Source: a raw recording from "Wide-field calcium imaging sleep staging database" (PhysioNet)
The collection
GCaMP recordings of 12 mice at 16.81 Hz, with each 10 s epoch scored by the authors as wake, NREM sleep, REM sleep or artefact. The database name indicates that it serves sleep staging.

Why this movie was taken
It is one recording of many, from mouse Ms5. This minute was picked to hold a change of scored state if there was one, not for what the images show, so it may be uneventful. The authors scored 0-30 s as NREM sleep and 30-60 s as REM sleep. A single view shows the whole dorsal cortex, front apparently up; outside the brain is black. GCaMP reports calcium; single cells are not resolved. Mid-grey is baseline, white +2.4%, black -2.4%, with one contrast for the whole movie, set separately for each movie. There are 504 frames over 60 s, each the mean of 2 (about 0.12 s apart); enlarged 4-fold. Spatial scale, genotype and correction for blood signals are not stated. The whole-brain mean appears to have been removed, so shared slow waves are hidden and regions can look opposed.
Question the movie can be used to ask: does the spatial pattern or timing of the cortical signal differ between the scored states, and if so where and when?

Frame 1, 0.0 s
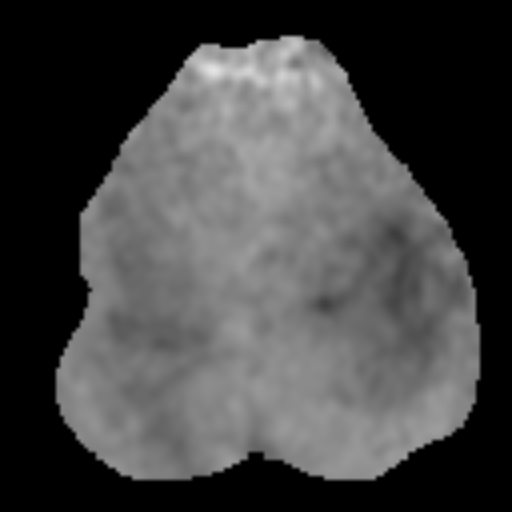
The dorsal cortex of this mouse is a sheet of interconnected areas: motor and frontal cortex in front, somatosensory cortex at the sides, retrosplenial cortex along the posterior midline and visual cortex behind. When neurons fire, calcium enters them and GCaMP brightens, so each point pools the activity of many cells and their processes, with some delay. In NREM sleep, cortical and thalamic circuits are known to alternate between depolarised, firing "up" states and silent "down" states that travel as slow waves. In REM sleep, cholinergic drive suppresses these waves, and another mouse imaging study reports strong retrosplenial and visual activity with low motor activity [PMC9653484]. The recording crosses a scored NREM-to-REM change at 30 s, so it can test whether regional patterns change with it.

The cortex is now scored as NREM. Lateral cortex, roughly the somatosensory territory, sits below the brain-wide mean on both sides, more deeply and broadly in one hemisphere, while midline and most posterior cortex lie near baseline. A local down state, uncorrected blood absorption or a standing difference between the hemispheres could each produce this, and one frame cannot separate them. With the mean removed, relative lows need not mean silence. The patchy bright frontal margin is probably vessel signal, because the rostral rhinal veins run along the border between olfactory bulb and frontal lobe [PMC4466257], though olfactory bulb activity could add to it.

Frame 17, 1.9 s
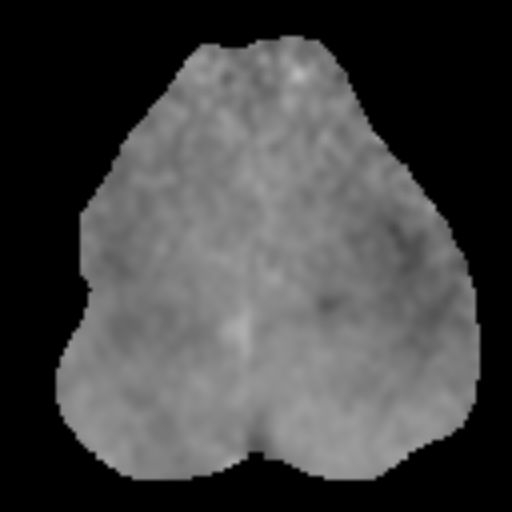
Medial cortex rises and falls relative to the rest of the brain in just over a second, as expected if a NREM slow wave recruits the midline more strongly than the sides. A narrow strip from frontal cortex to retrosplenial cortex strengthens by 0.6 s and is strongest at about 1.0 s, together with the frontal margin. The frontal part then weakens while a retrosplenial focus persists through 1.6 s, leaving only a faint patch beside the midline at 1.9 s. This later posterior decay hints at front-to-back travel, as reported for sleep slow waves along medial cortex, but the strip appears almost together along its length, so propagation is not established.

Lateral somatosensory cortex stays relatively low, deepest around 0.6-1.0 s; mean removal could exaggerate that opposition. The strip also follows the superior sagittal sinus, so a blood signal is a serious alternative. The frontal margin brightens and fades with it, suggesting a shared neural or vascular source.

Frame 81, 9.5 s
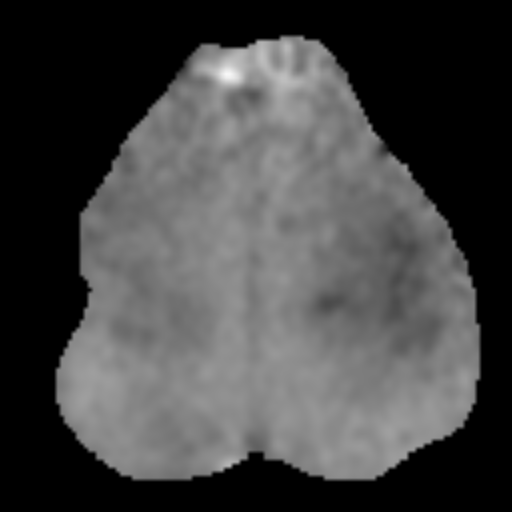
Somatosensory cortex of one hemisphere stays below the brain-wide mean throughout these 7.6 s of scored NREM, while its counterpart is only slightly low and visual cortex stays near or just above the mean. Cortical down states usually last a fraction of a second, so a low that keeps its place this long is unlikely to be one down state. Slower blood-volume changes, a baseline offset or a sustained hemispheric difference in activity fit better. On top of this standing low, both hemispheres dip and recover together: the deeper side sinks from about -0.5% at 2 s to -0.9% at 5 s and is back near -0.6% by 6-7 s. A small low patch at its medial edge recurs in the same place, perhaps over a vessel.

The frontal margin flares at 5.0-5.7 s, just as that dip bottoms, and it was also bright during the low near 1 s. The flare covers too little of the field to lower the rest by more than about 0.04% through mean removal. A shared vascular swing is one explanation; another is a hidden brain-wide fall, which would leave vessels and margins relatively bright and somatosensory cortex relatively low. The margin flares again on one side at 9.5 s with no comparable dip, and its patchy, adjacent highs and lows suggest vessels or motion as well. The retrosplenial focus fades, and no comparable midline strip returns.

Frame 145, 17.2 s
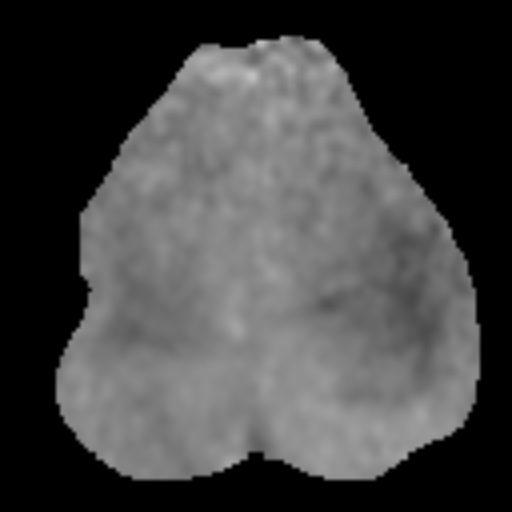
Somatosensory cortex keeps the same lopsided low, but its depth drifts over seconds: it is shallower at 10.9 s, then deepens again by 15.9-17.2 s, when the opposite somatosensory area also dips modestly. A fixed baseline offset therefore cannot be the whole story. Both hemispheres probably share a slow fluctuation, either in excitability or in blood volume, since arterioles are known to oscillate during NREM; this signal cannot separate them. Visual cortex stays near or slightly above the mean.

The frontal margin on one side plunges beyond the bottom of the scale at 10.9 and 12.0 s, then rebounds above baseline by 13.4 s. A swing that large, confined to the edge, fits motion or a vessel better than neural silence, and weakens the olfactory bulb reading. Removing the mean could slightly raise everywhere else during the plunge.

The midline, a thin low line for much of this stretch, is replaced at 17.2 s by a faint high, with a small retrosplenial patch beside it. This may be another medial slow wave, but one sample cannot show it.

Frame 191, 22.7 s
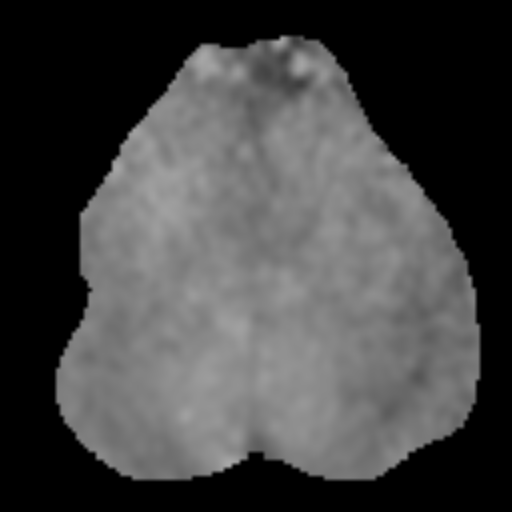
Somatosensory cortex of both hemispheres sinks and recovers together during scored NREM, which supports a shared slow drive. The lopsided low deepens and spreads by 18.1-19.0 s, persists on both sides through 20.9 s, then lifts at 21.7 s, leaving only a weak lateral remnant by 22.7 s. A cycle of several seconds is too slow for one slow wave; linked changes in arousal or arteriolar tone, or clustered slow waves, are more likely.

Medial cortex is relatively high as the low deepens, most clearly at 18.1-19.0 s. The high lingers frontally at 19.9 s, so it does not repeat the earlier hint of front-to-back travel. By 22.7 s the frontal midline is slightly low instead, tapering back from a dark frontal margin, as venous blood or motion could produce.

A frontal plunge also accompanied the shallower low at 10.9 s, so a brief arousal, movement or vascular event may link them. Mean removal can exaggerate the reversal.

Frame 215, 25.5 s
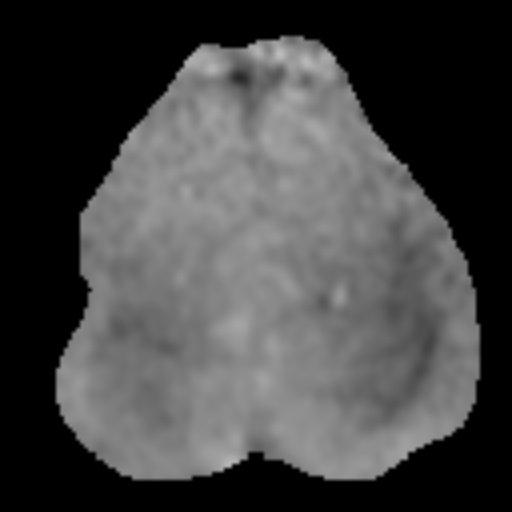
The dorsal venous system and somatosensory cortex move in opposite directions here. From 23.1 to 24.1 s, a narrow low runs back from the frontal margin along the superior sagittal sinus toward retrosplenial cortex, and its front spreads sideways into a T, as the sinus does where the rostral rhinal veins join it between olfactory bulb and frontal lobe [PMC4466257]. At the same time, somatosensory cortex on both sides climbs to just above the brain-wide mean, about +0.1% at 23 s, briefly erasing the lopsided low. More blood in the veins would absorb more light, and motion could add to it. Alternatively, a brain-wide rise hidden by mean removal would leave veins, which hold no neurons, looking relatively low. Synchronous neural silence would probably not be this narrow. The T shortens from 24.6 s, leaving a frontal stub by 25.5 s.

As the midline recovers, somatosensory cortex sinks again on both sides, with the same lopsidedness and a curved lateral band. This opposed timing recalls 10.9 s and strengthens a slow shared fluctuation, vascular or arousal-linked. The T itself is too small to shift the mean by more than about 0.05%.

A tiny bright spot emerges from about 24 s directly beside the recurring dark patch of medial somatosensory cortex. Such an adjacent pair suggests slight displacement of a vessel or other fixed feature. The cortex is still scored NREM, and nothing yet clearly marks REM.

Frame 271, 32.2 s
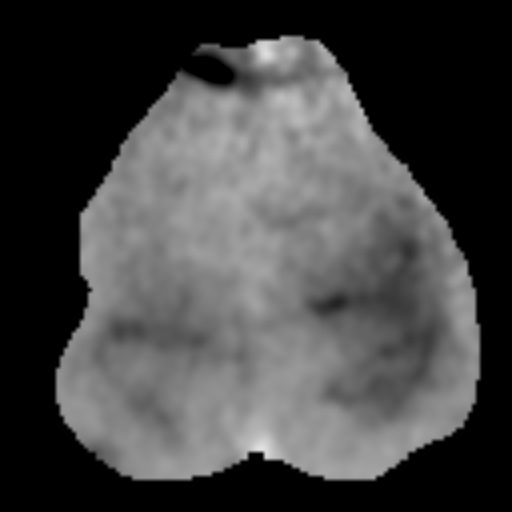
Somatosensory cortex sinks quickly below the brain-wide mean on both sides just after the scored boundary, from about 31 s, rather than steadily across it. Only its central part, including the recurring medial patch, dips near 29 s. It then eases by 30.5 s, when lateral somatosensory cortex of the less affected hemisphere stands slightly above the mean. By 32.2 s the low is deeper on both sides, still lopsided, and contains narrow dark streaks that suggest vessels filling with blood. Other work in mice reports large increases in cortical blood volume in both NREM and REM sleep compared with waking [PMC7758068], so vasodilation is plausible but not specific to REM. Because scoring uses 10 s epochs, the true transition need not fall at 30 s.

Medial motor cortex rises gradually on both sides from about 25 s, reaching +0.4% by 31 s. This began in scored NREM, and it differs from the reported REM pattern of motor suppression with occipital activation [PMC9653484].

The frontal margin on one side plunges within about 0.3 s by 27.8 s and stays low, with partial recoveries, far longer than around 10.9 s. So abrupt a step at the edge fits displacement or a vein. The bright spot beside the medial patch vanishes by 26.6 s.

The posterior notch brightens from about 28.5 s and stands out by 31.2 s, over a likely venous junction. Retrosplenial cortex beside the midline shows no broad rise.

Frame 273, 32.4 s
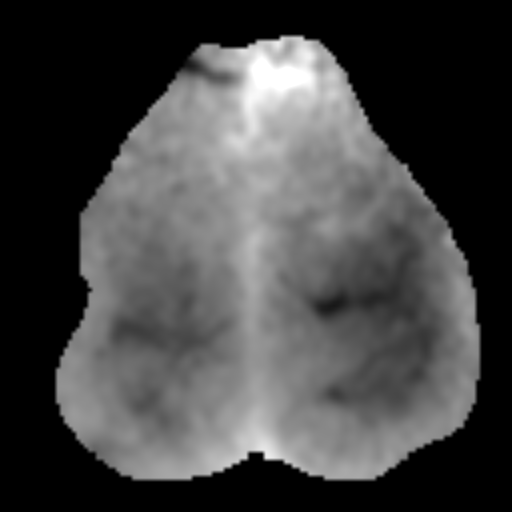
Medial cortex rises abruptly against the rest of the brain, within about a quarter of a second and early in scored REM. The midline strip steps up along most of its length by 32.3 s, from the motor region back to retrosplenial cortex, continuous with the notch that was already bright. The frontal midline and margin begin rising in the same sample and pass the top of the scale at 32.4 s, with a streak running back along the midline. The onsets lie within about one 0.12 s sample of each other, so they show no travel in either direction.

Blood volume usually changes over seconds, so a rapid medial burst of firing or a movement, such as a REM twitch, fits this speed better. The frontal streak follows the sinus that darkened at 23-24 s, and the neighbouring plunge shrinks simultaneously, so displacement or a venous pressure change probably explains the front. Retrosplenial activity remains possible behind it.

Somatosensory cortex keeps its lopsided low and deepens further on both sides. The flare would lower the rest by less than 0.1% through mean removal, too little to account for this alone. A hidden brain-wide fall would lower the areas that share it most and leave the sinus relatively bright, so one cause could produce both.

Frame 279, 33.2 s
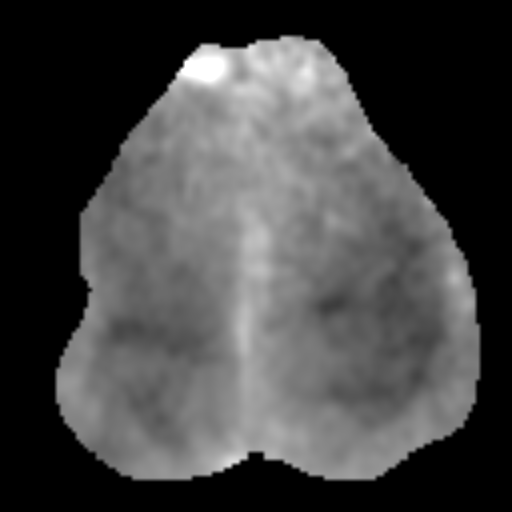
The medial event breaks up from the front within about 0.8 s, and probably combines a frontal movement or venous disturbance with a longer-lasting midline signal. At the frontal margin, the long-lasting plunge reverses to beyond the top of the scale by 32.7 s, briefly joining the flare across the midline. The original side then fades, leaving only the formerly dark side bright at 33.2 s. So fast a reversal, handed from side to side, fits displacement or venous blood shifting better than neural firing.

The midline is continuous from front to back at 32.7 s, then loses its frontal part, while a parietal-to-retrosplenial strip persists after the flare. Retrosplenial firing could outlast the front, but the strip is sinus-narrow and the posterior notch dims, so a vessel remains likelier.

Somatosensory cortex keeps its lopsided low, yet the streaks within it soften. Uniform mean removal would not change such local contrast, so small vessels may be partly recovering.

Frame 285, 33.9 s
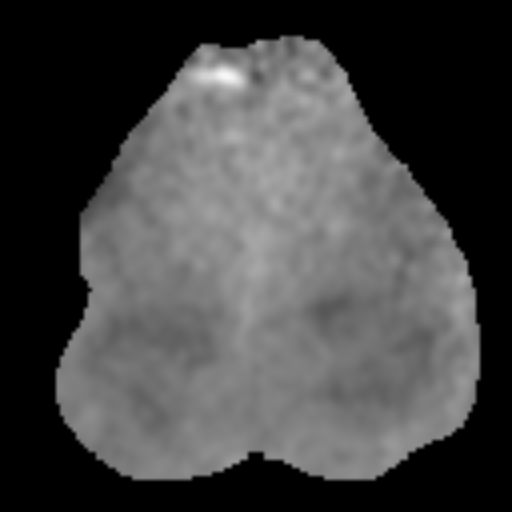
Medial and somatosensory cortex converge toward the brain-wide mean within about 0.7 s, in early scored REM. The parietal-to-retrosplenial strip fades to a trace as the somatosensory low becomes shallower on both sides and less lopsided. Mean removal shifts every region equally, so it cannot by itself reduce this contrast. A shared process is probably relaxing: the end of a brief arousal or movement, or blood draining from sinus and cortex differently. Lateral neurons regaining activity as medial firing subsides would also fit, and suits the speed better than slow dilation. Both signals wobble between neighbouring frames, perhaps with breathing or pulse, so their order is unclear.

The frontal focus shrinks to a thin bar but outlasts most of the midline strip, so the earlier front-first break-up does not describe the whole event. Its changing outline beside a mottled margin still favours vessel or tissue displacement. Retrosplenial cortex shows no sustained rise, so this medial event does not mark a lasting REM pattern.

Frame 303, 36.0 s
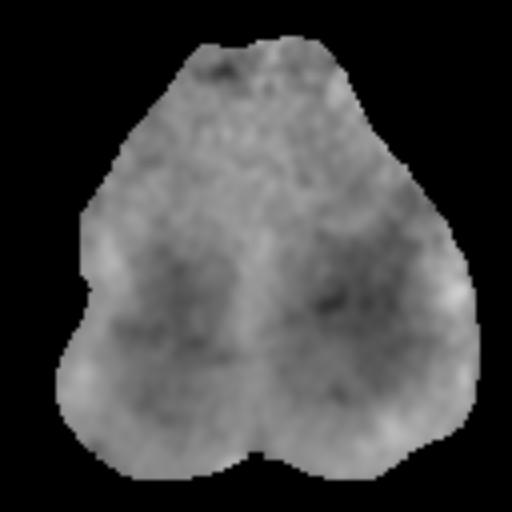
Somatosensory and adjoining parietal cortex sink below the brain-wide mean on both sides again in scored REM, so the convergence at 33.9 s was a brief pause, not a lasting relaxation. The low builds over about 1.5 s and is deepest at 36.0 s, still lopsided. It now reaches closer to the midline, while the lateral margins, probably auditory and temporal cortex, rise above the mean. Mean removal could lift those margins, but not create the spatial contrast. The recurring medial patch darkens again, favouring vessel filling, as reported for REM; reduced local firing remains possible.

The frontal focus flips from bright to below the scale by 34.6 s, then largely recovers, which again favours displacement or venous blood. The narrow midline strip peaks at the same time, while the posterior notch darkens; such opposite signs argue against one uniform blood change along the sinus. By 36.0 s the strip has softened into a broader midline band between the two lows, with no clear retrosplenial surge.

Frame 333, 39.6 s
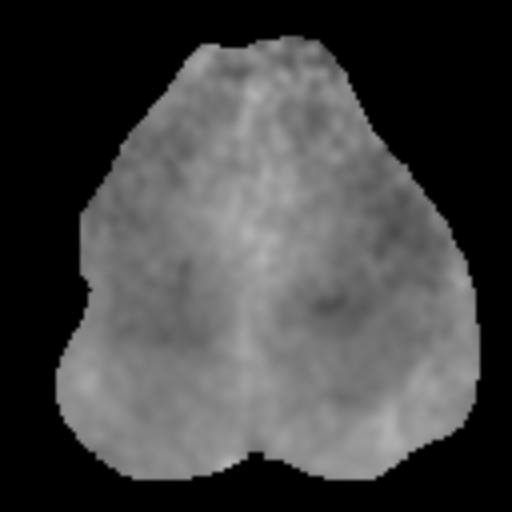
Medial cortex holds above the brain-wide mean for about 3 s of scored REM, longer than a single slow wave would usually last. The retrosplenial strip re-narrows by 36.6 s, is clearest at 37.8 s and fades by 39.6 s, so its softening at 36.0 s was brief. In front it opens into a wedge over medial motor cortex, still clear at 39.6 s. That wedge is wider than the sinus, making sustained medial motor activity more plausible there, while the posterior strip could still be venous.

Somatosensory cortex stays low on both sides through 38.4 s, then becomes shallower by 39.6 s, as the medial patch and streaks soften. Small vessels are probably emptying, though recovering local firing would also fit. The low persists more anterolaterally and lateral frontal cortex now dips, so the pattern is redistributing rather than simply relaxing; mean removal cannot create that change of shape. The frontal margin keeps flickering, and its persistent edge-bound highs and lows still suggest motion or vessels.

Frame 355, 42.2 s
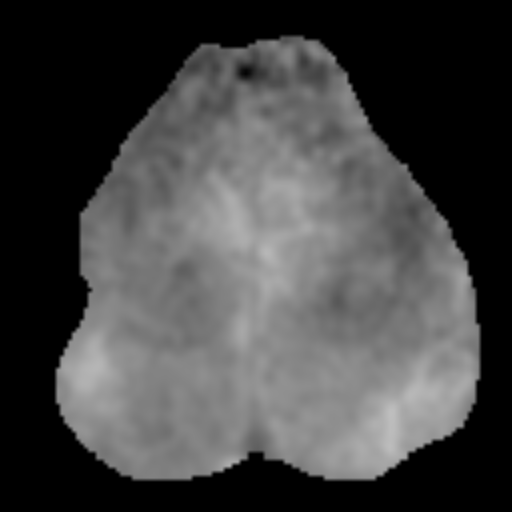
Medial motor cortex stays above the brain-wide mean on both sides of the midline, holding a high that predates this stage: it had reached a similar level, about +0.4%, by 31 s after rising since scored NREM, and dipped briefly during the flare near 33 s. It persists while the frontal margin swings from a flare at 40.4-41.4 s to a dark spot at 41.7-42.2 s, so that disturbance alone cannot explain it. Sustained motor-area firing remains plausible, although another study reports motor suppression in REM [PMC9653484]. By 42.2 s narrow curved and branching streaks within the high suggest vessels contribute. The thin frontal midline streak returns with the flare and fades after it, so that part of the earlier wedge was probably venous or movement-related.

Somatosensory cortex deepens again by 40.4-40.9 s, making its recovery at 39.6 s brief, then becomes shallower by 42.2 s as frontal cortex dims broadly. Posterolateral cortex, probably lateral visual and temporal areas, stays high on both sides, strengthening on one side by 40.9 s. Retrosplenial cortex shows only a narrow strip and the posterior notch darkens, so a broad REM-like retrosplenial rise is still absent.

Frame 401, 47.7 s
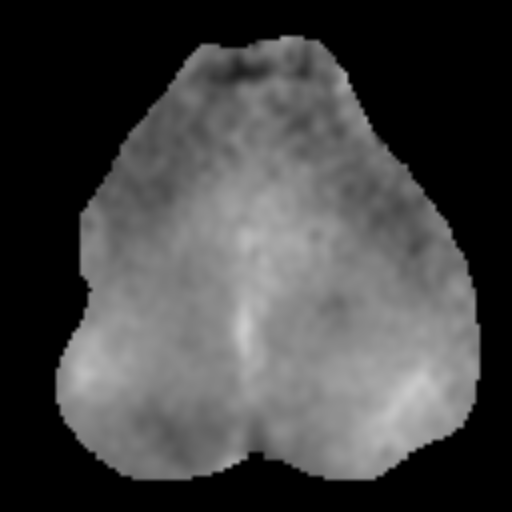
Somatosensory cortex climbs back to the brain-wide mean on both sides of the brain, ending the low that had persisted through the first 15 s of scored REM. Its central part, still near -0.3 to -0.5% at 45 s, reaches about +0.1% by 48 s, and the overall resemblance to the NREM layout fades over these three seconds. The recurring medial patch darkens at 43.2-45.9 s and then fades with it, as a small vessel emptying or recovering local firing would produce. Anterolateral cortex meanwhile keeps sinking, to about -0.6%, so the low has moved forward rather than simply lifted.

Medial motor cortex stays above the mean close to the midline, more strongly in one hemisphere, and outlasts the streaks seen at 42.2 s, which are blurred by 43.2 s. Those vessels therefore cannot explain all of it, although slow blood-volume change could also be this broad. Posterolateral cortex remains high on both sides. The retrosplenial strip strengthens, brightest at 46.8-47.7 s, but stays narrow beside a dark posterior notch, so it is still not the broad REM-like rise.

Medial visual cortex, near or above the mean in NREM, dips gradually, mainly in one hemisphere, while its lateral neighbour stays high. Mean removal cannot create that split; local inactivity or vessel filling could. The frontal margin keeps flickering.

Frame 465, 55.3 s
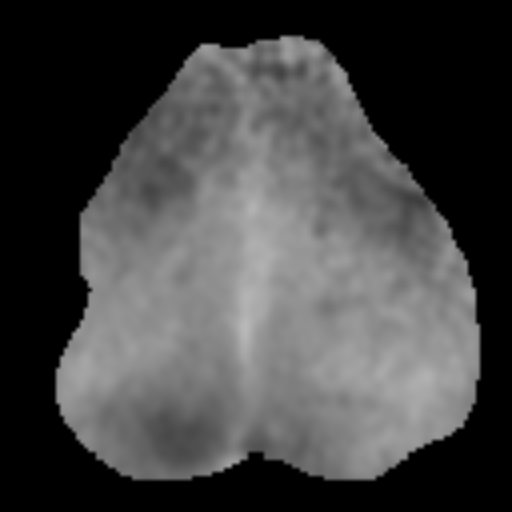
Visual cortex of one hemisphere keeps sinking below the brain-wide mean in scored REM, its low becoming a broad, rounded patch that passes from about -0.5% to -0.8% and is darkest at 55.3 s. The opposite medial visual area dims only slightly, so a purely brain-wide REM drive would not explain the imbalance. Slow local vasodilation or reduced firing would fit, and the smooth growth over more than 7 s leans toward blood.

Posterolateral cortex, by contrast, brightens to a peak near 50 s, more strongly opposite the visual low, then fades by 54.0-55.3 s. That high was therefore a passing episode. Its brightest streak follows, over much of its length, the curved lateral band that was low at 24-25.5 s, so a fixed structure such as a vessel probably contributes, with local visual or temporal activity around it still possible.

The retrosplenial strip weakens by 50.2-51.5 s, returns by 52.8 s, and by 55.3 s runs forward into medial motor cortex as a soft midline band, so sinus and cortex remain inseparable. The anterolateral low persists while central somatosensory cortex sits at or slightly above the mean. This late-REM layout differs from the lopsided NREM low, but emerged gradually, well after 30 s.

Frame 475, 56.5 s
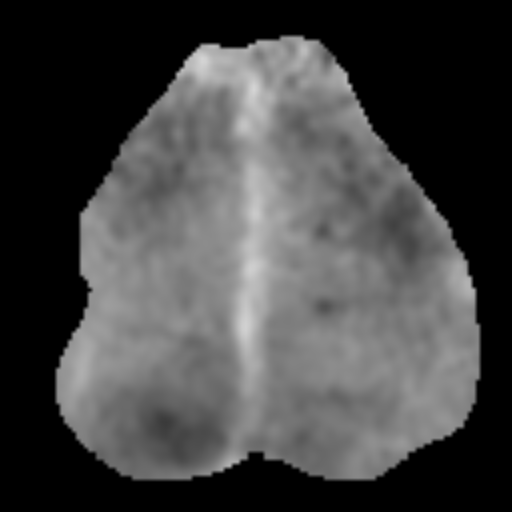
Medial cortex brightens abruptly against the rest of the brain, in late scored REM, and the soft midline band sharpens into a narrow strip. After wavering until 56.2 s, the strip strengthens from retrosplenial to motor cortex at 56.3 s, and the frontal midline and margin join by 56.4 s, outlining the sinus and its frontal veins. As near 32.3 s, the steps are too close together to show travel in either direction. A brief twitch or venous pressure change probably shifts the sinus or its blood. Its narrowness and the frontal flare favour that over a broad medial burst of firing, although retrosplenial firing could add to it.

Small dark spots in medial somatosensory and parietal cortex of one hemisphere also stand out at 56.5 s, as vessels might, but the anterior one had already flickered.

The visual low holds its place through the surge, so it is probably a separate, slower process. The anterolateral low eases in one hemisphere and becomes more focal in the other, a change of shape that mean removal cannot create.

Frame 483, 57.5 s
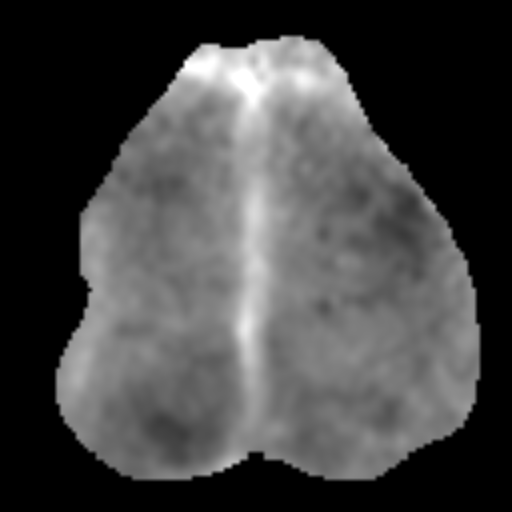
Medial cortex and the frontal margin keep brightening, a continuing rise broken by brief dips, which favours changing blood in the dorsal veins or small movements over sustained medial firing. The parietal-to-retrosplenial strip stands about 1.2% above flanking cortex at 56.5 s and 1.6% at 57.5 s, when the frontal margin exceeds the scale, but drops to 0.8% at 57.1 s and 1.1% at 57.4 s. The front dips with it. Two dips a quarter of a second apart do not give a rate. A weak oscillation at 3.1 per second has run through the cortex since the start of the movie with almost unbroken phase. Mice can breathe at such rates in sleep [PMC4877487], but a beat this steady across NREM and REM could equally come from the instrument.

At 57.0 and 57.5 s the bright strip meets the frontal margin in a T, matching the dark T at 23-24 s with reversed sign. Less blood in the same sinus and frontal veins could produce this, as could a hidden brain-wide fall that leaves the veins relatively bright. Retrosplenial firing could still contribute.

The fine dark streaks in parietal and visual cortex, probably vessels, stand out at 57.1-57.4 s and soften at 57.5 s. The one-sided visual low keeps its place, supporting a separate, slower process.

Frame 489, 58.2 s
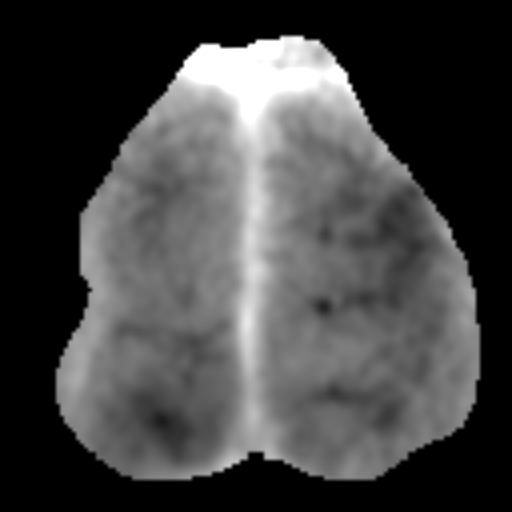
The front of the brain undergoes a sustained vascular or mechanical disturbance in late scored REM, while the sinus flickers behind it. The frontal margin saturates from one side across to the other between 57.5 and 58.2 s, and a bright wedge grows back into the frontal midline. The strip behind wavers, clear at 57.5, 57.9 and 58.2 s but weaker at 58.0-58.1 s, so the saturated front and the strip no longer dip together. The dips are unevenly spaced, a quarter to a third of a second apart, so breathing is possible but no rhythm is established.

Fine branching lines run toward the midline in parietal and posterior cortex of both hemispheres, sharpest at 58.0-58.1 s as the strip dims, then partly soften at 58.2 s. Their shape strongly suggests surface vessels, filling or shifting slightly, rather than firing; similar branches appear in another recording of this mouse, both dark and bright. The flare may mark a movement or the start of an arousal, which this signal cannot confirm.

The visual low keeps its place; its slight deepening, like that of the anterolateral low, could partly reflect mean removal during the flare.

